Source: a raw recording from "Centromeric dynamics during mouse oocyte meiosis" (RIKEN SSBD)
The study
A collection of confocal time-lapses of mouse oocytes in meiosis, on SUMO, PIAS ligases, Sgo2 and PP2A at centromeres, and on centromeric cohesion.

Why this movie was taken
It is one of several recordings of oocytes expressing a dominant-negative PIAS tethered to kinetochores, with either a cleavable or, as here, a non-cleavable (nc) Rec8 fragment in the fusion; cleavability is inferred from the construct names. This oocyte expresses mNeonGreen-PIAS(dn)-Rec8f(nc)-CENP-C. Left: fluorescence, maximum projection of 10 planes 2.6 µm apart; green is mNeonGreen on the fusion, magenta is H2B-mCherry (chromosomes). Right: transmitted light, middle plane only. 0.119 µm per pixel, 30 µm field. 147 frames about 6.02 min apart, 0 to 879 min; three are missing and black. The stage at the first frame is not recorded. Whole-field jumps are probably microscope re-centring. Images are smoothed, gamma 0.8, with one fixed contrast per channel for this movie, so a weak channel can show mostly background; bleaching is uncorrected. The projection hides depth. The recording was not chosen for what it shows and may be uneventful.
Question the movie was meant to answer (inferred): where and when is the fusion signal seen, and how do the chromosomes behave over time in an oocyte expressing it?

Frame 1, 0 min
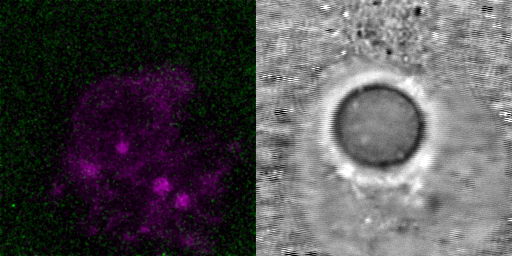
This mouse oocyte is still in prophase I arrest, with its nucleus (the germinal vesicle) intact. Transmitted light shows a smooth nucleoplasm free of granules and, within it, a single compact nucleolus about 10 µm across. H2B-mCherry marks chromatin that is still decondensed: a faint haze partly follows the nucleolus, and a few brighter foci are probably chromocentres, where pericentromeric heterochromatin from several chromosomes clusters. No individual bivalents can be made out.

When arrest ends, the envelope normally breaks down, 20 bivalents condense, and a spindle attaches to their kinetochores. At anaphase I, separase cleaves the cohesin subunit Rec8 along chromosome arms so that homologues part, while Sgo2 and PP2A protect centromeric Rec8 and hold sister chromatids together until meiosis II.

The fusion uses CENP-C to carry a dominant-negative PIAS to kinetochores, probably to impair local SUMO ligation. Because its Rec8 linker should resist separase, PIAS(dn) should stay tethered through anaphase I, whereas a cleavable version could be released.

No fusion signal is yet convincing: mNeonGreen appears as scattered specks inside and outside the nucleus, without centromeric foci. Probably little protein has accumulated, perhaps because its mRNA was recently introduced, but weak expression below detection is also possible.

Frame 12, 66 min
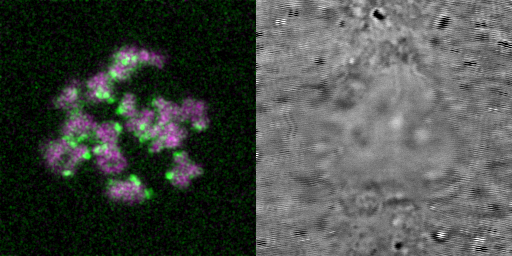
The oocyte has left prophase arrest and entered meiosis I, presumably through Cdk1-cyclin B activation. At 30 min the nucleus and nucleolus still have sharp outlines. By 36 min the nucleolus is reduced to a small ring in this plane, and by 42 min it is gone and granular cytoplasm crowds the fading nuclear border, so germinal vesicle breakdown falls at about 30-42 min. The chromatin first coarsens into strands, then compacts into separate bodies, though touching bivalents cannot be counted.

The fusion becomes visible at 42 min and forms strong foci by 54-66 min, many paired or at the ends of chromosome bodies, as expected for centromeres of telocentric mouse chromosomes. A weaker signal also covers the chromatin. This abrupt loading suggests that dilute cytoplasmic protein reached the kinetochores once the envelope opened, which weakens my earlier guess of too little protein; continued translation or cell-cycle-regulated CENP-C binding could also contribute.

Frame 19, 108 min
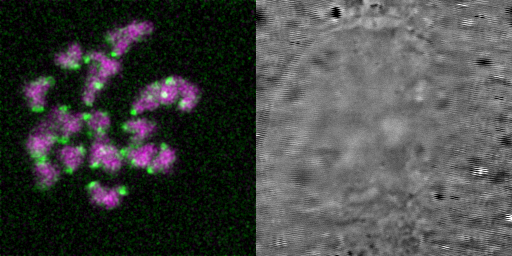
The oocyte is in early prometaphase I, and its chromosomes are still condensing into distinct bivalents rather than aligning. The clustered chromatin at 66 min resolves by 84-108 min into compact rods and V-shaped bodies, and H2B-mCherry becomes denser within them. Several bodies still touch or overlap in projection, so 20 bivalents cannot be counted.

The set also spreads gradually, from about 18 to 21 µm along one axis, with no plate or common orientation. In other mouse oocytes, early microtubules push bivalents outward before alignment; that is probably starting here, though no microtubules are labelled. The granule-free zone persists around them, its wrinkled border seen at 72-84 min perhaps marking residual membranes.

The fusion stays in discrete terminal foci, so centromeric tethering is stable, while its chromatin-wide signal weakens relative to H2B. One peripheral bivalent carries foci at both ends, as expected for homologous centromeres, but is rod-like at 96-102 min and bent again at 108 min. That gives no evidence of lasting bipolar tension, although tilting could contribute.

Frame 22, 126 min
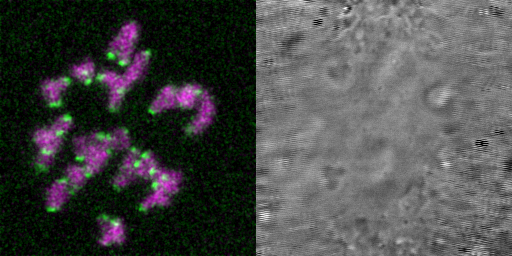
The oocyte remains in early prometaphase I, and its bivalents are still being pushed or carried outward rather than brought to a plate. Chromosomes now occupy about 26 µm along the long axis, up from about 22 µm at 108 min, while the width changes little. One isolated bivalent moves steadily away from the rest, and a chromosome-poor space opens near the middle by 120-126 min as neighbouring bodies regroup into oblique chains.

In other mouse oocytes, a growing microtubule mass displaces bivalents to its surface, where they form a belt before biorienting. A similar rearrangement is probably under way, but without labelled microtubules, and with depth projected, a true ring cannot be confirmed.

The fusion stays in terminal, often paired foci, so centromeric retention survives this movement. The foci share no common axis, and the outlying bivalent's two foci draw closer rather than apart, arguing against stable bipolar tension there, although tilting could contribute. The border of the former nuclear area becomes less distinct, consistent with continued dispersal of residual membranes.

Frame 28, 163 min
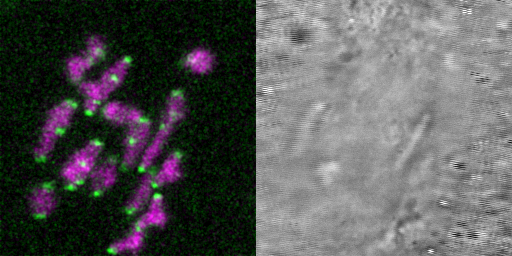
The oocyte is moving from outward chromosome dispersal into the first alignment and stretching of its bivalents, still in prometaphase I and without a plate. The curved chain beside the former gap breaks up between 126 and 138 min. One bivalent from it becomes a thin, straight rod about 6-7 µm long, which persists to 163 min and is also visible in transmitted light. Several other bivalents lengthen along roughly the same oblique direction, some with fusion foci at opposite ends. This suggests that homologous kinetochores are beginning to be pulled toward opposite poles of an emerging bipolar spindle lying along that axis, though no microtubules are labelled.

The process is uneven: one outlier drifts away and stays compact, while the far outlying bivalent turns back toward its neighbours after 138 min. Bivalents also enter the chromosome-poor middle, which weakens the belt interpretation, although projection could hide a ring. The fusion remains in bright terminal foci, so its tether withstands the probable pulling, and homologues show no clear sign of separating.

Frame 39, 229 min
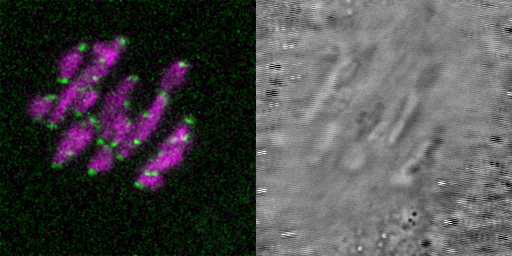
The oocyte is in mid-prometaphase I: most bivalents now lie parallel along one axis, and outliers are being drawn in, but no plate has formed. Chromosomes occupy about 19 µm along that axis, down from about 24 µm at 163 min, with little narrowing across it. Progress is uneven. One compact bivalent stays apart until 193 min and is no longer isolated by 205 min, while the others split into two groups around a gap at 187-193 min before redistributing.

From 205 min many rods carry fusion foci at opposite ends. This strengthens the earlier inference that homologous kinetochores are pulled toward opposite poles of a bipolar spindle, though attachments are not labelled. The bivalents' staggered positions suggest their pulling forces are not yet balanced at the equator. In other mouse oocytes this phase takes hours, so slow congression cannot be blamed on PIAS(dn).

Paired foci at some ends probably mark sister centromeres. Fusion remains at centromeres, and no anaphase-like separation of homologues is visible.

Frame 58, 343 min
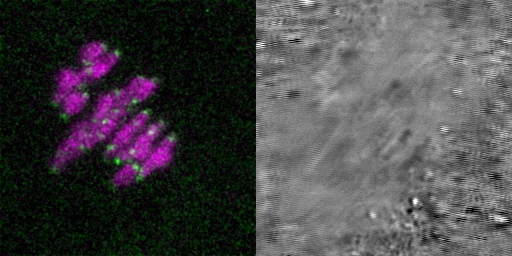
The oocyte remains in prometaphase I: its bivalents stay oriented along one probable spindle axis, but congression toward the equator is incomplete and partly reversible. Their spread along that axis fluctuates between about 15 and 19 µm. Two bivalents lie apart on one polar side at 247 min and have rejoined the group by 265 min; a different small group is detached at 325 min and back near its neighbours at 343 min. At 343 min several rods lie side by side, while others form an end-to-end chain about 16 µm long, whose internal fusion foci argue against one overstretched bivalent.

Faint striations parallel to the bivalents in the granule-free cytoplasm are probably spindle fibres. Poleward pulling therefore seems established, but its balance, or attachment stability, is probably still being corrected. About five hours after envelope breakdown many mouse oocytes are better aligned, yet one recording cannot attribute this to PIAS(dn).

Fusion remains at centromeres, with somewhat dimmer foci that bleaching could explain, and homologues show no concerted separation.

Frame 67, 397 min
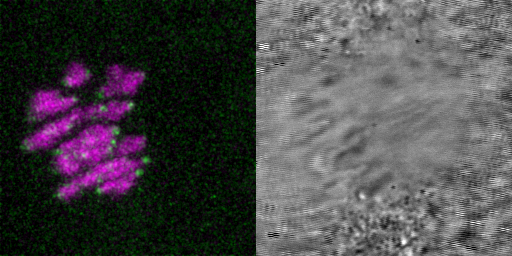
The oocyte briefly comes close to a metaphase I plate, then loses some of that order, so it is still in late prometaphase I. The chromosome set is tightest along the spindle axis at 355-361 min, about 12-14 µm deep compared with about 16 µm at 343 min. At 379-385 min most bivalents still lie side by side with fusion foci aligned along one edge, as expected if many kinetochores face the same pole at similar distances. A separate end-to-end chain never joins them, and the whole set is again about 15 µm deep. By 397 min the band has loosened into oblique rows, with gaps and a small compact body apart, and the set spans about 17 µm. Poleward forces are therefore still unbalanced, probably because some attachments are weak or being corrected.

The bivalents and the fibre-like striations turn together by roughly 20°, strengthening the spindle-fibre interpretation and suggesting rotation of the whole spindle, or of the oocyte.

Fusion remains in terminal foci on both sides of several bivalents. Homologues show no coordinated parting, so separase has probably not yet been activated.

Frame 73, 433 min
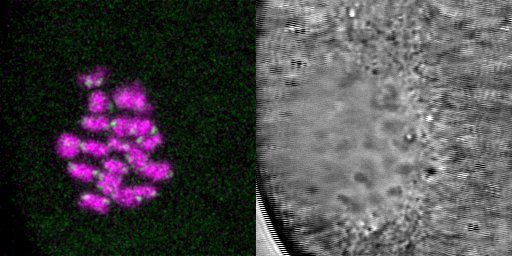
The oocyte remains in late prometaphase I while its whole spindle probably tips until it is viewed nearly end-on, then partly tips back. From 403 to 415 min the long rods shorten together into compact, well-separated bodies, and the fibre-like striations disappear. By 433 min many bodies are elongated again, now along a different direction. Loss of tension could also shorten bivalents, but such coordinated change and recovery fits rotation better.

Seen end-on at 415-421 min, roughly 20 chromosome bodies fill a disc about 15 µm wide, as expected for 20 bivalents. Fusion foci lie over many of them, consistent with centromeres at ends facing the viewer, so tethering continues. Chromosomes remain staggered along the probable axis at 433 min, with no clear parting of homologues.

The cell edge comes into view near the chromosomes, so the spindle may be migrating toward the cortex, though oocyte rolling or re-centring could contribute. Some loosening I reported at 397 min may also have been tilt.

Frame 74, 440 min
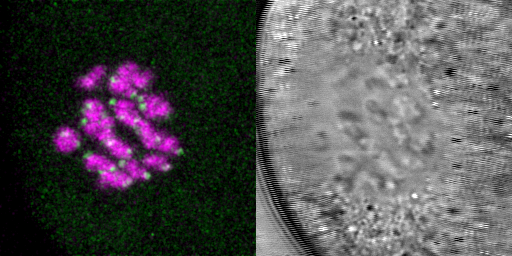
The oocyte is still in late prometaphase I, and its spindle probably turns again while the bivalents stay out of register along it. In this single 6-minute step, most elongated bodies swing together by roughly 20° to a common oblique direction. Such a shared turn points to rotation of the whole spindle, or of the oocyte, rather than independent reattachment of each bivalent.

Two oblique chains, about 8-10 µm long, now flank a gap. Fusion foci along their length as well as at their ends suggest several bivalents in series, so no equatorial plate has formed. One compact round body beside the group carries two close foci; it may lack bipolar tension or be viewed nearly end-on.

The cell edge is slightly closer and the granule-free zone reaches almost to it, which modestly supports cortical migration, though oocyte rolling remains possible. Fusion stays at centromeres, and homologues do not part.

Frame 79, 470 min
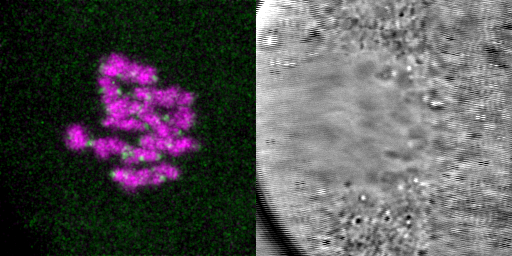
The oocyte is still in late prometaphase I, and its spindle has probably swung until one pole points toward the nearby cortex. The bivalents share a diagonal orientation until about 452 min, turn gradually through 464 min, then lie in longer rows roughly perpendicular to the cell edge at 470 min. Fibre-like striations reappear along the same direction, so the whole spindle probably rotated and tipped back into the imaging plane; oocyte rolling could contribute.

The chromosomes themselves come no closer to the edge, so this interval does not support further cortical migration. They still span about 15 µm along the axis, with several bivalents in series and no plate.

The compact body on the cortical side stays separate and short while the others turn and elongate. This makes an end-on view less likely and weak or absent bipolar tension more likely. Fusion foci persist at centromeres, though many are dim, and no two homologue sets part, so anaphase I has not visibly begun.

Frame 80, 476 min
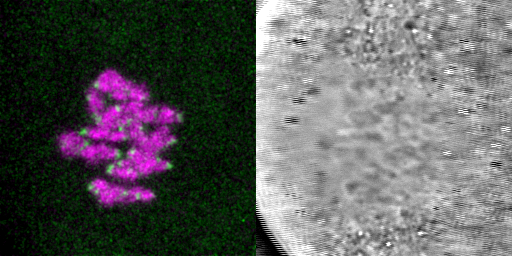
The oocyte remains in late prometaphase I, and its bivalents keep the orientation they reached at 470 min while shifting locally within the set. Chromosomes and the nearby cell edge move by similar amounts in the same direction, so this step is mostly whole-oocyte motion or re-centring and adds no evidence for cortical migration.

The compact cortical-side body now abuts its neighbouring rod, closing the narrow gap between them, but it stays rounded and has not elongated. Contact could be overlap in projection, so weak or absent bipolar tension remains the likelier reading for that body.

Bivalents still lie staggered over about 14-15 µm, slightly less than before but within earlier fluctuation. Several ends pointing away from the cortex now carry clear fusion foci, as expected if their kinetochores face that pole; the improved visibility probably reflects small tilts or focus rather than new loading. Homologues show no concerted parting.

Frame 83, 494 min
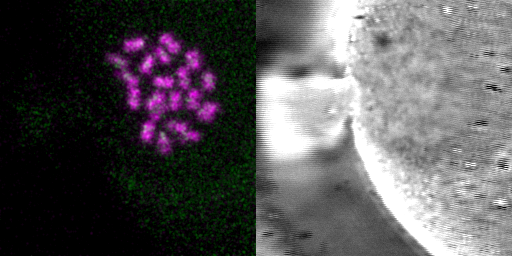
The oocyte most likely enters anaphase I in this interval. At 482 min the bivalents are still stretched but packed within about 13 µm along the spindle. By 488 min they resolve into more, shorter bodies without a common axis: about 40 chromatin maxima replace 33-35, while total H2B-mCherry stays the same. Homologues separating would do this; 20 intact bivalents turned end-on would instead give about 20 bodies, as they did at 415 min.

By 494 min only about 20 small bodies remain, many about 2 µm long, in a disc about 12 by 15 µm just beneath the cell edge. Their total H2B-mCherry is about 40% lower than 6 min earlier, as expected if one set of 20 dyads is in view and its partner has left the imaged volume. The view also jumps, so the missing set cannot be located, and some of the loss could come from the new focal level. The rounded body at the oocyte surface, with faint mNeonGreen background, is probably the first polar body beginning to bulge.

Fusion signal still lies over many bodies, so it remains tethered as homologues part. Oocytes with the cleavable fusion also keep foci at this stage, so this does not by itself show the effect of the non-cleavable linker.

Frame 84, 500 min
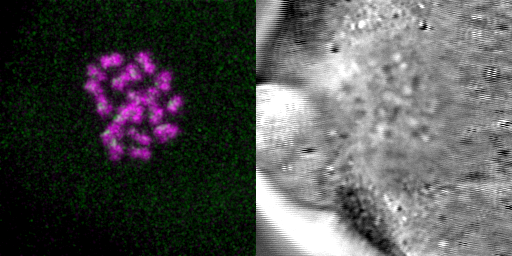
The chromosomes in view stay together as one anaphase set and do not part again. Total H2B-mCherry remains near the reduced level of 494 min, a little under 60% of that in the undivided set at 488 min, so these about 20 bodies are probably dyads whose homologous partners lie outside the imaged volume. Most outer bodies keep their neighbours while the disc contracts slightly, to about 11 by 14 µm, and several central bodies draw into an oblique, touching row, as expected when dyads gather toward a pole; a small tilt could contribute. The partner set is still not seen, so parting remains inferred from the missing chromatin.

Transmitted light now shows mottled cytoplasm over the chromosomes and a broader rounded lobe beside the oocyte. Faint mNeonGreen haze reaches into the lobe's area, as expected if oocyte cytoplasm fills it, so it is probably the growing first polar body, although the change in focal level prevents measuring its extrusion.

The fusion persists as small foci on many bodies, a few apparently paired, as expected for sister centromeres in a dyad, so its centromeric tether holds.

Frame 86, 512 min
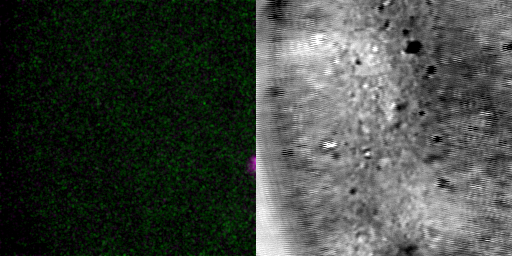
The chromosome set moves away from the cortex into the oocyte, as expected in late anaphase I, while the surface beside it is deeply indented. At 500 min the set lay just inside the indented surface; at 506 min its visible part lies roughly 10 µm further in, still about 12-13 µm across. By 512 min it has moved at least another 6 µm and only the margin of one H2B-mCherry body remains in view. The cell edge meanwhile shifts slightly the other way, so simple re-centring does not explain the movement; spindle elongation carrying the inner set inward probably does, though rolling or a change of focal level could add to it.

The deep notch at 506 min, facing the chromosomes at the junction with the earlier lobe, is probably the furrow cutting off the first polar body. The smooth contour at 512 min probably reflects a different section through the surface. The partner chromatin set is not in view, so this remains an inference.

Small mNeonGreen foci persist on several bodies at 506 min, so the fusion is still tethered there; the absence of foci at 512 min means that the centromeres have left view, not that the tether has released.

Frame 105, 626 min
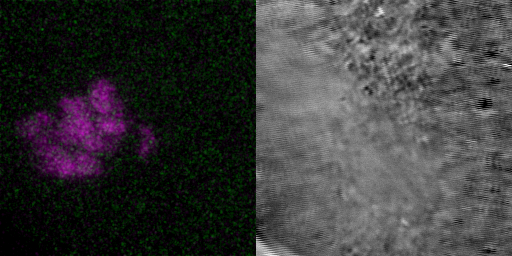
The oocyte has completed anaphase I, and the chromosomes left inside now disperse instead of holding a metaphase II plate. At 530 min two H2B-mCherry masses lie more than 20 µm apart, on either side of a deep cleft bridged by a rounded neck, best read as oocyte and first polar body sets; a labelled neighbouring cell is less likely.

By 548 min one set forms a compact band about 12 by 6 µm, with many fusion foci toward the cell interior, as expected for dyads that moved centromere-first toward one pole. PIAS(dn) therefore stays tethered through anaphase I. Oocytes with the cleavable fusion also keep foci at this stage, so retention alone does not show that cleavage was blocked.

The band lengthens to about 18 µm at 566 min, then breaks into irregular clusters with small outliers. The smallest separate bodies at 584 min each hold about 2.5% of the set's H2B-mCherry, half of what one of 20 dyads should hold. This points to sister cohesion already lost on some chromosomes, although dimming with depth and unequal chromosome sizes make it uncertain, and other bodies are large enough to be dyads or pairs. Foci become scarce while H2B also dims and blurs, so depth or bleaching could mimic fusion loss.

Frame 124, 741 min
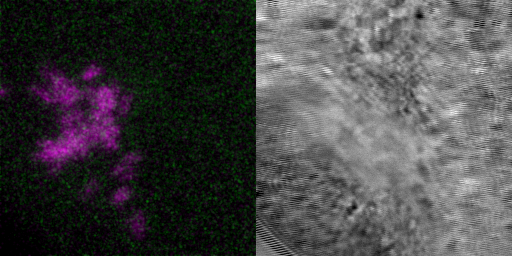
The oocyte still has not formed a metaphase II plate; its chromosomes keep scattering and regrouping, about four hours after anaphase I. The clumped set at 626 min sends out arms and small outliers by 644-662 min, loosens around gaps by 686 min, and spans about 28 µm at 722 min. At 741 min the main mass has partly closed up again, but a string of small bodies trails from it.

Fibre-like striations emerge in and beside the granule-free zone from 644 min. The outliers at 722-741 min lie roughly along them, so chromosomes are probably being carried along a spindle without balanced attachment. Isolated outliers typically hold about 2.5% of the visible H2B-mCherry, the share of one of 40 chromatids, where a dyad should hold about 5%. This favours lost sister cohesion: single chromatids cannot biorient. PIAS(dn) might cause this by weakening Sgo2-PP2A protection, but nothing here reports protection, and dyads dimmed by depth in a prolonged prometaphase II remain possible.

No fusion focus stands out from background. With H2B blurred too, this cannot be read as release.

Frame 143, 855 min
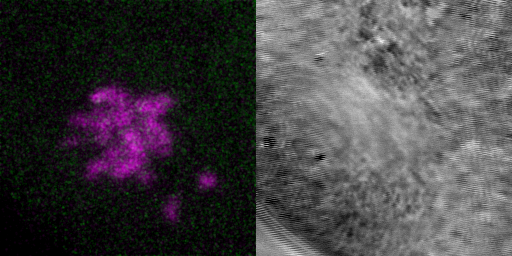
The oocyte stays in a meiosis II-like state with a probably bipolar spindle that still fails to align its chromosomes, nearly five hours after the spread following anaphase I began. Fibre-like striations remain clear, and small chromosome bodies lie beyond both ends of the main mass roughly along them, about 25 µm apart at 795-837 min. Chromosomes are therefore probably being drawn toward either pole, not trailing to one side.

The central mass, about 11-14 µm wide, keeps reshaping. At 819-837 min a denser band lies roughly across the fibres beside a small gap, resembling a partial plate, but by 855 min it is ragged again. One flank's outliers are then gone, having merged or left view, while two persist on the other.

The outliers remain small, mostly about 2-3.5% of the visible H2B-mCherry, closer to single chromatids than to dyads. Unbalanced chromatids would therefore fit, although polar dyads dimmed by depth in a prolonged prometaphase II remain possible. Chromatin stays condensed and no second division is seen, so the oocyte has probably not exited M phase. No fusion focus is convincing, and bleaching or depth could explain that.

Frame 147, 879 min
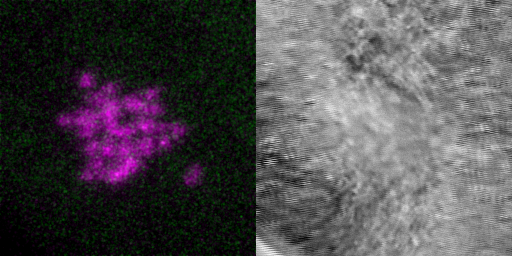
The oocyte ends the recording in the same misaligned, meiosis II-like state, but small chromosome bodies now visibly come and go on both sides of the main mass along the probable spindle axis. One of the two bodies on the cortical flank joins an arm of the main mass at 861 min, and neither is clearly isolated at 867 min. A body then stands about 12 µm from the centre on the opposite flank, and by 879 min it or another lies against the mass. Meanwhile a cortical-flank body reappears at 873 min and lies farther out by 879 min. Identities cannot be tracked between frames, and depth could hide some bodies.

In human cells that lose sister cohesion during a prolonged metaphase, single chromatids are found off the plate, with paired sisters still at the equator [PMC3149067]. A similar mixture would fit this pattern, in which a large central mass persists while small bodies stray, but dyads repeatedly losing attachments remain possible. The ragged mass stays condensed around small gaps, without a plate or anaphase. A lone mNeonGreen speck on the 873 min outlier does not persist, so late tethering of the fusion remains unresolved.

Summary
In oocyte meiosis I, a spindle pulls homologous kinetochores apart once separase cleaves arm Rec8, while Sgo2-PP2A protects centromeric Rec8 so that sisters stay joined until meiosis II. This oocyte began in prophase arrest and broke down its nuclear envelope at about 30-42 min. Chromatin condensed, and the fusion loaded onto centromeres from 42 min. Bivalents spread outward until about 126 min, then by 163 min lengthened along a shared axis, and by 229 min many carried fusion foci at opposite ends, so they were probably bioriented. Congression stayed incomplete: the set came closest to a plate at about 355-385 min and loosened again, and the whole spindle probably rotated repeatedly. Anaphase I most likely began at 488-494 min, when chromatin bodies multiplied and then about 40% of H2B-mCherry left view. By 530 min two chromatin masses lay either side of a deep cleft. The set left in the oocyte was compact at 548 min, then dispersed. From 626 to 879 min its chromosomes scattered and regrouped along a probable spindle without forming a metaphase II plate.

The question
The movie answers partly. Fusion location is clear in meiosis I: no convincing signal at 0 min, then terminal, often paired centromeric foci from 42 min, well shown at 229 and 440 min. Foci at 494-506 and 548 min show that tethering outlasts anaphase I. That does not prove the linker resisted cleavage, because two oocytes with the cleavable fusion also keep foci after anaphase I. Later absence, as at 879 min, is uninterpretable because H2B also blurred and bleaching is uncorrected. Chromosomes biorient but stay staggered, segregate homologues, then fail to align. The partner set was out of view as homologues parted (494-512 min). The same two cleavable oocytes regathered their chromosomes into compact sets after anaphase I, while two other non-cleavable ones also kept stray bodies; this links scattering to the non-cleavable fusion, but few oocytes were compared.

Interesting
1. Chromosomes scatter after anaphase I, with small bodies coming and going on both flanks of the main mass (795-879 min). Isolated bodies typically hold about 2.5% of visible H2B-mCherry, against about 5% for a dyad at 494 min, so some are probably single chromatids that have lost sister cohesion and cannot biorient; dyads dimmed by depth are the alternative. Confidence: high for misalignment, moderate for single chromatids, low for PIAS(dn) as cause. Test: chromosome spreads counting chromatids, Rec8 and Sgo2 staining, and comparison with PIAS-inactive fusions.

2. Bivalents stretch early yet remain in end-to-end chains for hours (229-476 min). Biorientation may precede balanced congression, perhaps with unstable attachments. Oocytes with the cleavable fusion are also staggered shortly before anaphase I, so the non-cleavable linker is unlikely to be the cause. Confidence: fairly high for stagger, low for mechanism. Test: labelled microtubules, cold-stable fibre and Mad2 staining, with controls lacking PIAS(dn).

3. Bivalents and fibre-like striations turn together (385-470 min), suggesting rotation of the whole spindle before anaphase. Oocyte rolling could do the same. Confidence: moderate for shared rotation, low for active spindle movement. Test: full-depth imaging with tubulin and cortical landmarks, with and without actin inhibition.

